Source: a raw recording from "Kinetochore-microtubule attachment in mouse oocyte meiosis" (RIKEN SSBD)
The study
The authors ask how the stability of kinetochore-microtubule attachments is regulated in space and time during meiosis I in mouse oocytes, including the part played by Aurora B and C kinases.

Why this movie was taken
It is one of several similar recordings of oocytes expressing an H2B-tagged (chromatin-targeted) FRET sensor of Aurora B/C activity, apparently made to follow the sensor when the Aurora inhibitor AZD1152 is added. The archive says 500 nM was added 1.5 h after nuclear envelope breakdown, but the frame of addition is not recorded, and this oocyte may be an untreated control. Left: confocal fluorescence, maximum projection of 5 planes 5 µm apart; green is the donor channel, magenta the acceptor. They are scaled separately, so hue is not a calibrated ratio. Right: transmitted light, middle plane only. 47 frames, about 5.03 min apart, 0 to 231.3 min; the stage at the first frame is not recorded. Field 30 µm, 0.119 µm per pixel. Images are smoothed, with fixed contrast; bleaching is uncorrected. Whole-field jumps are probably microscope re-centring on the chromosomes.

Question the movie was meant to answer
Does the sensor signal on the chromosomes change over time, and what do the chromosomes do meanwhile?

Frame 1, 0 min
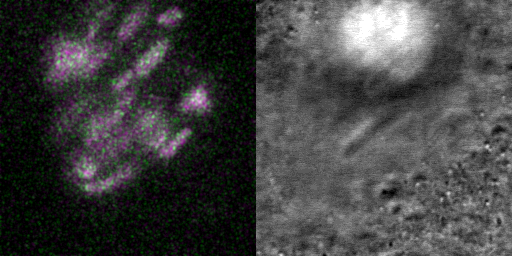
This oocyte is already in prometaphase I: its bivalents are condensed, and several are drawn out along one shared axis. Each of the 20 bivalents is a pair of homologous chromosomes joined by crossovers, and must be captured by microtubules of an acentrosomal spindle. In mouse oocytes bivalents stretch as that spindle elongates (PMC12457643), so pulling toward two poles has probably begun, although microtubules are unlabelled. Aurora B and C, carried on chromosomes by the chromosomal passenger complex, phosphorylate kinetochore proteins that grip microtubules. This loosens faulty attachments, but must be outweighed once bivalents are correctly stretched. The H2B-tagged sensor reports the kinase-phosphatase balance along chromatin rather than specifically at kinetochores. In the commonly used design, phosphorylation lowers FRET (PMC4798973), raising donor relative to acceptor; AZD1152 would therefore shift the balance toward acceptor, if this oocyte receives it.

Alignment is far from complete: rods and blurred masses, some rods several micrometres long, spread over about 18 µm both along and across the shared axis. One bivalent is even visible unlabelled in transmitted light, parallel to the labelled rods. They lie in a smooth zone that excludes granular cytoplasm, as a spindle region does. The bright, refractile sphere about 10 µm wide beside them is more probably an oil droplet left by injection than a nucleolus, which should be gone by this stage. Both sensor channels mark the chromatin, and their noisy mixture gives a starting point, not a measure of kinase activity.

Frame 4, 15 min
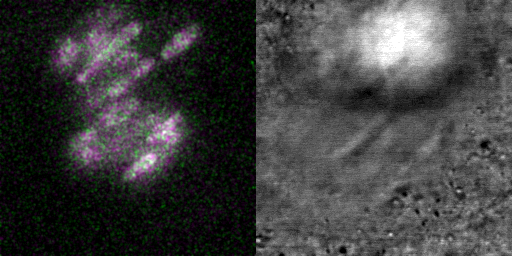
The spindle is gathering the bivalents toward its equator while keeping the shared tilt they already had. Over 15 minutes their spread along the rods' axis falls by about a fifth, from a standard deviation of 5.0 to 3.9 µm, while their spread across it hardly changes. The compact mass that lay apart at 0 min draws in beside its neighbours, so that the group forms a ragged belt running roughly across the rods' long axis. That is the belt-like arrangement known from prometaphase I in this species (PMC12457643), in which homologous kinetochores come to be pulled toward opposite poles and each bivalent is stretched along the spindle axis. The pull is inferred, since neither microtubules nor kinetochores are labelled, but faint parallel streaks in the granule-free zone fit a spindle with chromosomes in it.

Alignment is unfinished. Between 10 and 15 min one rod separates from the end of a long chain and lies apart along the presumed axis, as if one pole's pull briefly won. The refractile sphere persists unchanged, as an oil droplet would.

Both sensor channels still mark the chromatin, and their ratio shifts by no more than about 3%, so no change in Aurora B/C activity can be read here.

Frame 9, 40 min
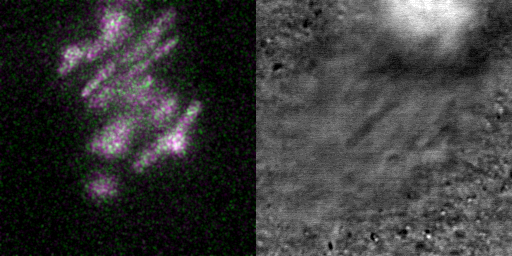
Bivalents are still trading places in prometaphase I: one joins the plate as another leaves it. The rod that lay apart at 15 min is back against its neighbours by 20 min, as expected if its kinetochores gained a balanced pull. From 25 min a small, compact mass emerges at the opposite end of the belt and moves about 4 µm, mostly between 25 and 35 min and mainly along the presumed spindle axis toward one pole. This is probably a bivalent with unequal attachments, though its roundness may only mean that it is tilted, and entry from another focal depth remains possible.

Elsewhere the rods stay parallel, and several look slimmer and better separated by 40 min, suggesting sustained bipolar stretching. Spindle order therefore persists while some attachments seem to be remade, a job Aurora B/C is known to promote. Both sensor channels still mark the chromatin, with no sustained shift between them, so these movements cannot be tied to changing kinase activity.

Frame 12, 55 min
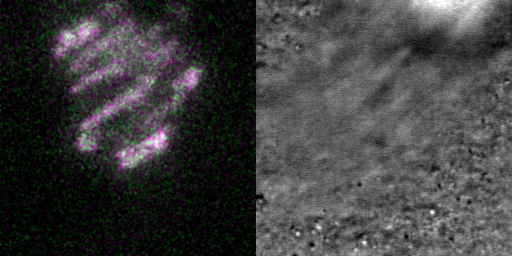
The spindle is pulling its stray chromatin back in, so prometaphase I is moving toward a tighter plate. The compact mass that left the belt reaches the nearest edge rod by 45 min, and by 50 min no detached mass remains on that side. This fits a bivalent whose kinetochores regained opposing pulls, probably after an unstable attachment was replaced. Its identity is lost among its neighbours, however, and a change of focal depth could contribute.

Congression is still incomplete. A small mass sits at the poleward end of a long central rod at 50 and 55 min, and could be the returning bivalent or another one; a second mass lies toward the opposite pole. Most rods remain parallel, consistent with continued bipolar stretching, although the longest may be overlapping bivalents merged by projection.

Donor and acceptor remain mixed along the chromatin. The brightest edge rod looks slightly richer in acceptor at 55 min, but this is local and noisy, not evidence that Aurora B/C activity has fallen.

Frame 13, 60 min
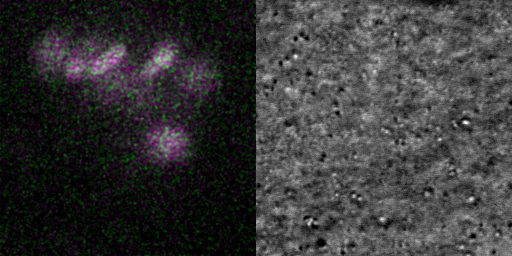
The chromosomes probably did not collapse or scatter in these five minutes; the microscope now seems to be sampling a different depth of the oocyte. Granular cytoplasm replaces both the smooth spindle zone and the refractile sphere in transmitted light, while much of the chromatin turns dim and blurred, so the bivalents cannot be matched one to one with those at 55 min.

At least two short rods, each about 4-5 µm long, remain sharp and keep nearly the same oblique tilt as before. This suggests that some bivalents are still held along the spindle axis, and argues against wholesale loss of bipolar order. The rounded mass lying apart could be a misaligned bivalent, one seen end-on, or several out of focus, so it is not good evidence of lost attachment.

Handling during AZD1152 addition could disturb focus like this, but so could drift or re-centring. Both sensor channels fade together, with no clear shift toward acceptor, so Aurora B/C inhibition cannot be inferred.

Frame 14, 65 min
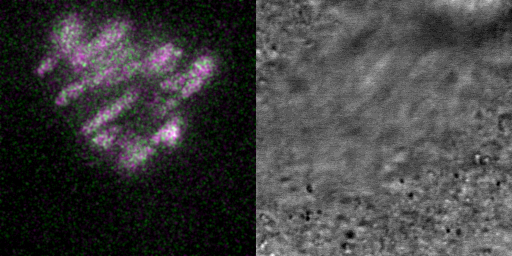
The spindle is still holding the bivalents in bipolar order, so the disruption at 60 min was mainly a change of depth rather than chromosome collapse. The smooth, granule-free zone with its faint oblique streaks is back, and sharp rods again lie mostly parallel to those streaks. One slender rod is about 8 µm long, as expected of homologues pulled toward opposite poles against their crossovers, although overlapping bivalents could lengthen it in projection. The isolated mass at 60 min was probably a blurred part of the group, since chromatin now fills much of the gap around that region.

The bivalents have not formed a tight plate: rods are staggered along the presumed spindle axis, and a small mass lies at one edge. This weakens my 55 min suggestion of steady tightening, and fits continuing prometaphase I, with opposing pulls not yet balanced on every bivalent.

Donor and acceptor recover together, so the brightening reflects focus, with no readable change in Aurora B/C activity or evidence of AZD1152.

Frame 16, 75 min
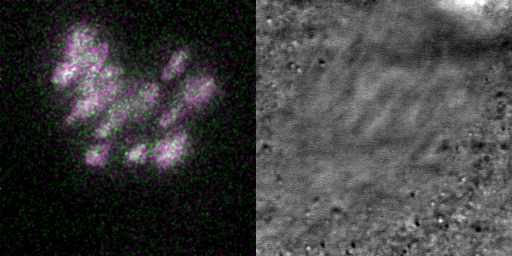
The spindle still holds the bivalents in bipolar order, but they keep changing places along its axis rather than settling onto a plate. At 70 min the rods are sharp and parallel, and one chain of chromatin spans nearly 15 µm, too long to be one bivalent. By 75 min a separate rod about 4 µm long lies toward one pole where the chain's end had been, which supports two or more bivalents overlapping in projection. This weakens my reading of unusually long rods as strong stretching. One bivalent has probably slid poleward, but a depth change could also have exposed the gap, since the group on the far side now looks blurred and merged.

The rods also seem to tilt about 10° more steeply, perhaps because the spindle turned slightly. Several transmitted-light streaks coincide with labelled rods, so part of what I took for spindle texture is probably the bivalents themselves.

Donor and acceptor stay mixed, giving no sign of altered Aurora B/C activity.

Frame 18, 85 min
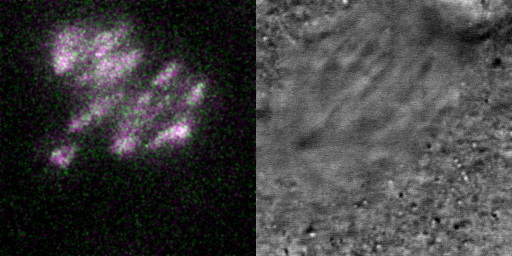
The spindle still holds the bivalents in bipolar order but has not settled them onto a plate, so attachments are probably still being adjusted. At 80 min a long rod runs into a compact mass at its poleward end; by 85 min about 2 µm of dark space separates them, with the rod itself still about 7 µm long. This again suggests neighbouring bivalents overlapping in projection, one perhaps slipping poleward by about 1 µm. The mass cannot be confidently matched to any at 75 min: the nearest candidate would have had to move mostly across the spindle axis.

Bivalents and transmitted-light streaks now lean together about 5-7° less steeply than at 75 min, partly reversing the earlier tilt, so the spindle may be rocking slightly. The edge chromatin changes from compact to tapered, from stretching or tilting in depth.

One slender rod looks richer in acceptor at 80 min but mixed again at 85 min, so I read it as noise, not falling Aurora B/C activity.

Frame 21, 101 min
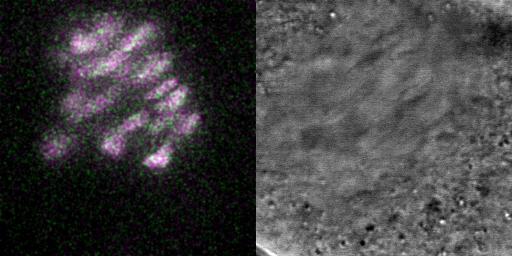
The spindle keeps the bivalents stretched in parallel but is still not balancing every one at the plate. The clearest event is a late, fast one: between 96 and 101 min the bright edge bivalent slides about 3 µm poleward relative to its neighbours, opening a gap from chromatin it had touched. A slight turn of the spindle may account for part of this; the rest fits attachments changing so that one pole's pull briefly wins. The compact mass nearest that pole never rejoins, only blurring and sharpening with depth, so it probably lacks a balanced attachment. Elsewhere, slender rods about 4 µm long separate from a clump, probably by shifting in depth.

The droplet recedes only 1-2 µm along the spindle axis while a bright line, probably the oocyte surface, enters on the opposite side, about 24 µm from the chromosomes. The spindle may be drifting slowly through the cytoplasm toward that surface, although rolling of the oocyte remains possible.

Donor and acceptor stay mixed, so there is no readable Aurora B/C change.

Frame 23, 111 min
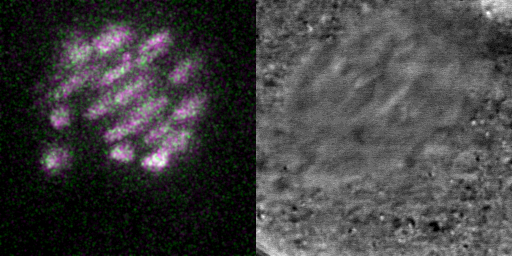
The spindle keeps most bivalents stretched in parallel, but it still holds several away from the plate, so opposing pulls remain unequal late in this sequence. A short rod about 3 µm long stands clear of the blurred pole-side chromatin by 106 min, and by 111 min it has become a compact mass about 2.4 µm wide. Loss of stretch, as when one homologue's kinetochores lose their opposing pull, would explain this, but so would tilting end-on. It lies near the compact mass that never rejoined, which has only sharpened, while a dimmer rod lies apart toward the opposite pole. Chromatin is thus left out on both sides.

Two central rods now appear about 8-9 µm long, but faint pinches suggest bivalents overlapping end to end. The edge bivalent that slid poleward stays there without a further large jump, so its fast phase has ended. The oocyte surface comes about 1 µm nearer the chromosomes, so the spindle's slow drift, or a slow roll of the oocyte, continues.

Donor and acceptor remain mixed on plate and outlying chromatin alike, so no Aurora B/C change is readable.

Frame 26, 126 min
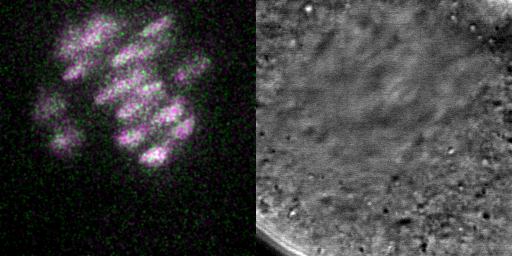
The spindle keeps its bivalents under bipolar tension, and one of them may now gain balanced attachment. The compact mass beside the bright edge bivalent stays about 2.7 µm wide through 121 min. By 126 min it is a rod about 4 µm long, parallel to its neighbours and nearer the main group. Opposing pulls on its homologous kinetochores would explain this, though so would tilting out of an end-on view.

Balance is still uneven. The rod toward the opposite pole moves about 1 µm farther out by 116 min and stays apart, while the two pole-side masses blur without joining the plate. Several long central rods resolve into shorter ones, supporting end-to-end overlap in projection.

The oocyte surface lies a little under 1 µm closer to the chromosomes, so the slow approach continues. Actin-driven migration to the cortex is known in meiosis I (PMC6959240), but rolling of the oocyte remains possible.

Donor and acceptor stay mixed, with no sustained Aurora B/C shift.

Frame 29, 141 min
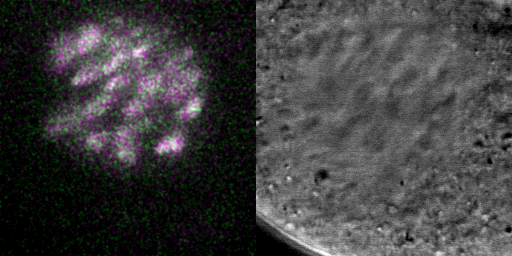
The spindle still holds the bivalents in parallel, but plate and outliers merge into one rounder array, so balanced attachment is not being reached steadily. The two pole-side masses stand clear at 131 min. By 136 min a long strand of chromatin reaches the upper one, and the lower lies 1-2 µm closer to the main group, with another compact mass between them. The array's full length along the spindle axis therefore shrinks from about 16 to 15 µm, while chromatin fills the former gap and average axial spread rises by about 10%. Both outliers could be congressing, but plate bivalents may also be slipping poleward, or new ones coming into focus. The opposite-pole rod is also lost in blurred chromatin by 141 min, and the rods lean nearly 10° more steeply after 136 min, so a turn or tilt of the spindle probably contributes.

The bivalent that lengthened at 126 min is compact again by 131 min, then hard to follow among its neighbours; that lengthening was not evidence of lasting balanced attachment.

The oocyte surface comes nearly 2 µm closer to the chromatin, consistent with continued slow drift. Donor and acceptor stay mixed as the chromatin blurs, giving no readable Aurora B/C change.

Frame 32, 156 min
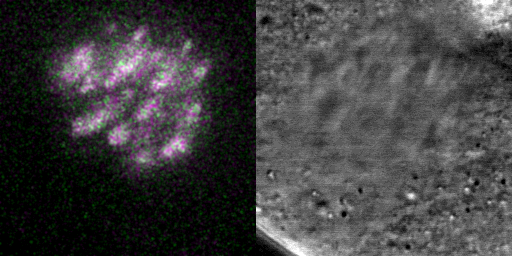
The spindle still has its bivalents in bipolar order, and the side facing the oocyte surface is becoming more compact. The long strand reaching that way loses its tip steadily, shortening from about 10 to 6 µm; its end shifts roughly 2 µm plateward relative to the bright edge bivalent, which stays about 4 µm long. A compact mass nearby also shifts about 2 µm inward, mostly between 146 and 151 min, then stands out clearly at 156 min. Both could reflect congression as attachments become better balanced, but the strand is probably overlapping bivalents sliding past one another, and the mass's identity is uncertain. The array remains broad, with no separation of homologues.

The oocyte surface is now roughly 2 µm farther from the chromosomes, while a refractile edge, probably the droplet, re-enters opposite. This weakens my reading of sustained migration to the cortex and favours to-and-fro drift or rolling.

Donor and acceptor stay mixed, with no sustained Aurora B/C shift.

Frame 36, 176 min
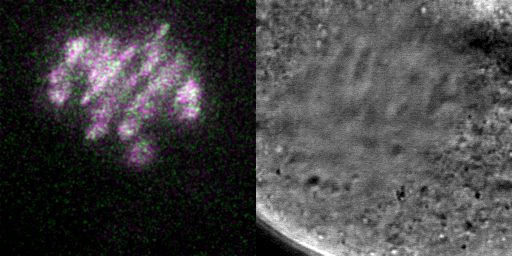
The whole spindle appears to turn while its bivalents draw closer together. Between 156 and 176 min the rods' shared axis swings by about 15-20°, mostly by 166 min, and transmitted-light streaks steepen over the same interval. The turn carries many bivalents sideways without any change of attachment. Over the same period the chromatin brightens by roughly a quarter in both sensor channels while its area shrinks and its total signal hardly changes, as expected of compaction rather than altered Aurora B/C activity.

Balance is still uneven. By 166 min three compact masses and the bright edge bivalent line the side facing the oocyte surface, with dimmer space between them and most of the plate. By 176 min two pole-side pieces lie closer to the central chromatin, but the outermost mass, dimmer and about 2.5 µm wide, stands alone.

After 171 min the edge bivalent disappears from its place, and a broader bright mass lies about 4 µm away, where a neighbouring rod had been. It may have congressed rapidly alongside that neighbour after its attachments changed, but spindle rotation or loss of focus could also explain this.

These shifts are not the coordinated homologue separation of anaphase I. The surface comes about 1 µm nearer, and donor and acceptor stay mixed.

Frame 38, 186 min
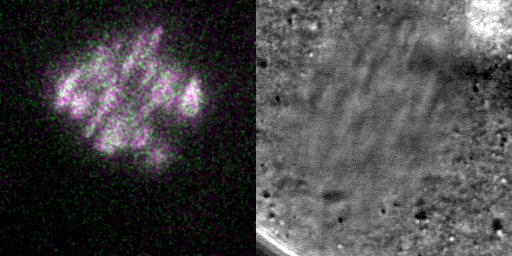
The spindle still holds its bivalents in bipolar order without balancing all of them at the plate. On the surface-facing side, the outermost mass stays about 3 µm from its nearest neighbour, so its inward pull has not won. Between 181 and 186 min, that neighbour and the rod end beside it broaden into a blurred, nearly continuous group. They may have tilted, or more bivalents may have come into view.

At one flank, the two masses first merge, then by 186 min resolve into a rod about 4 µm long, parallel to the axis, and a compact mass beside it. Stretching between opposing kinetochores would explain this, as would tilting. A darker patch opens mid-array, but rods run past it on both sides, so this is not the coordinated homologue separation of anaphase I.

The oocyte surface recedes by roughly 1-2 µm as the droplet approaches, mostly after 181 min, which further weakens steady migration to the cortex. Donor and acceptor stay mixed, with no readable Aurora B/C change.

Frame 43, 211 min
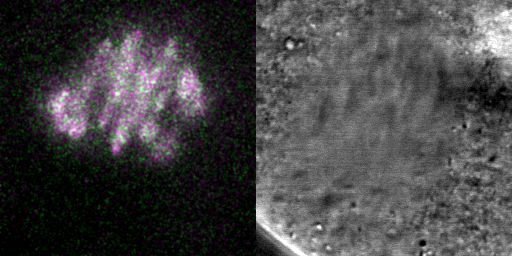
The spindle still holds the bivalents in bipolar order, with outlying ones moving individually rather than settling together. On the surface-facing side, the bulky chromatin resolves by 196 min into a rod and two compact masses. Between 201 and 206 min the middle mass moves roughly 2 µm plateward relative to the rod tip, while the outermost one stays behind, blurring with depth. This could be one bivalent congressing after its attachments changed while its neighbour's remain unequal, although overlap makes identities uncertain.

After 206 min one flank shifts about 2-3 µm toward the surface-facing pole while the opposite flank shifts slightly the other way, and the rods stand about 10° steeper. That pattern suggests the whole spindle turned, so the flank bivalents need not have slipped. Rods still run through the middle of the array, with no homologue separation of anaphase I.

The oocyte surface returns about 1 µm nearer, supporting small to-and-fro movement or rolling. Donor and acceptor stay mixed, with no readable Aurora B/C change.

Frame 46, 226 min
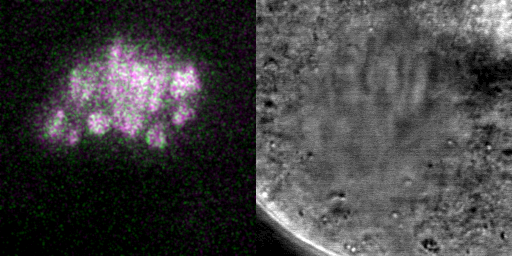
The bivalents still show no homologue separation, but by 226 min many no longer appear stretched along the spindle. The flank bivalent near the droplet shortens from a rod over 4 µm long to a mass about 3 µm wide by 221 min. Most rods in the central array then blend into blurred chromatin in the last five minutes, ringed on the surface-facing side by compact masses. Weakened opposing pulls at kinetochores could let bivalents recoil, but tilting of the spindle toward the viewing axis would also round and merge them. Parallel streaks persisting in transmitted light, probably chromosomes or spindle fibres, argue against general loss of bipolar order.

At the opposite flank, bulky chromatin resolves into a rod and a round mass, which moves about 1.5 µm toward the centre after 221 min, mainly across the axis. Compact masses still line the surface-facing edge, so the bivalents are not yet evenly balanced.

The oocyte surface lies nearly 2 µm nearer, its closest so far, so slow net approach fits better than movement that merely cancels out. Donor and acceptor stay mixed, so no Aurora B/C change is readable.

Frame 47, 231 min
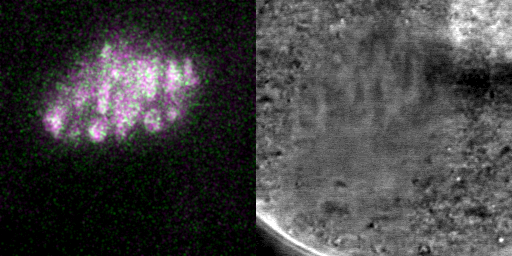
The spindle still holds its bivalents under bipolar pull, and homologues have not separated by the last frame. Rods about 3.5-4 µm long reappear at the edges and in parts of the central array, and the rounded flank mass near the droplet is again a rod, although much of the centre stays blurred. Parallel streaks in transmitted light now span more of the belt. This partial recovery within five minutes makes the rounding at 226 min more likely tilt or depth than bivalents recoiling from lost tension.

On the surface-facing side, one compact mass moves about 2 µm plateward while its neighbour shifts about 1 µm the other way. Kinetochore pulls may still be unequal there, but a turn of the spindle by perhaps 10° could explain much of this, since the opposite tip also swings sideways. The array is now only about 11 µm long along the spindle axis, against 16-18 µm around 111-121 min, so bivalents have drawn together even though several masses still line its edge.

Donor and acceptor remain mixed on rods and outliers alike. Apart from the defocused frame at 60 min, their background-subtracted ratio has stayed within a few percent throughout, so no large loss of Aurora B/C activity occurred during the recording. Treatment before the first frame cannot be excluded.

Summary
In meiosis I, microtubules pull the homologous kinetochores of each bivalent toward opposite poles while crossovers resist; Aurora B/C loosen faulty attachments so that they can be remade. The bivalents are already condensed, with a shared tilt, at 0 min, so bipolar order had probably begun before recording; by 15 min they are gathered into a ragged belt. From 25 to 50 min one mass leaves the belt and returns, consistent with attachment turnover. The disruption at 60 min is mainly a change of depth, reversed by 65 min. An edge bivalent slides poleward by about 3 µm at 96-101 min, and outlying masses persist, especially on the surface-facing side. From about 136 min the rods' axis swings round by some 45-50°, and the array tightens: its length along the axis falls from 16-18 µm (111-121 min) to 11-12 µm (from about 190 min). The rounding at 226 min is probably tilt. Homologues never separate; since prometaphase in mouse oocytes normally lasts hours, this alone does not show delay.

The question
The movie answers most of this. The chromosomes stay in bipolar order, shift individually, and draw together, but neither settle into a clean plate nor enter anaphase I. The sensor's balance hardly changes: apart from the defocused frame at 60 min, the background-subtracted acceptor/donor ratio stays within about 4% of its mean. A large change would have been visible. In a sibling oocyte of this dataset (L11) the ratio nearly doubles within 35 min, with donor falling as acceptor rises, as expected when phosphorylation is lost (in the common design phosphorylation lowers FRET, PMC4798973). That oocyte later draws out a chromatin bridge, from about 170 min. So no comparable loss of Aurora B/C activity, and no effective AZD1152 addition of that kind, is seen during this recording. The oocyte may be an untreated control, or may have been treated before the first frame; a change of a few percent, or one confined to kinetochores, would be missed. What does change is brightness: chromatin roughly doubles in mean signal and gains about a quarter in total, in both channels together. Compaction explains much of the first; more sensor or a change of depth could explain the second. Known treatment and calibrated ratios are needed.

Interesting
1. Outlying masses recur on the surface-facing side (111, 176 and 226 min). One pole may pull more strongly, or some bivalents may have unequal attachments. The bias is moderately certain, its cause is not. Kinetochore and pole markers with finer z-sections would test it.

2. The shared rod axis steepens by roughly 45-50° between 136 and 216 min, while the droplet and surface stay in broadly similar directions. Meanwhile the oocyte surface comes about 4 µm nearer the chromosomes, from 24 µm at 91 min to about 20 µm at 231 min, mostly by 141 min and with reversals of 1-2 µm afterwards. The spindle probably turned within the cytoplasm and drifted slowly toward the cortex, as actin-driven migration would do (PMC6959240). I am moderately confident of the turn and less so of the migration, since oocyte rolling and tilt in depth contribute. Tracking both poles in 3D, with and without actin inhibition, would distinguish these.

3. Some units switch between rod and compact mass within 5-10 min (121-131 and 221-231 min). This could be fluctuating stretch, which would alter kinetochore tension, or simply tilting. I favour tilting, with low confidence. Measuring 3D distances between homologous kinetochores at shorter intervals would decide.

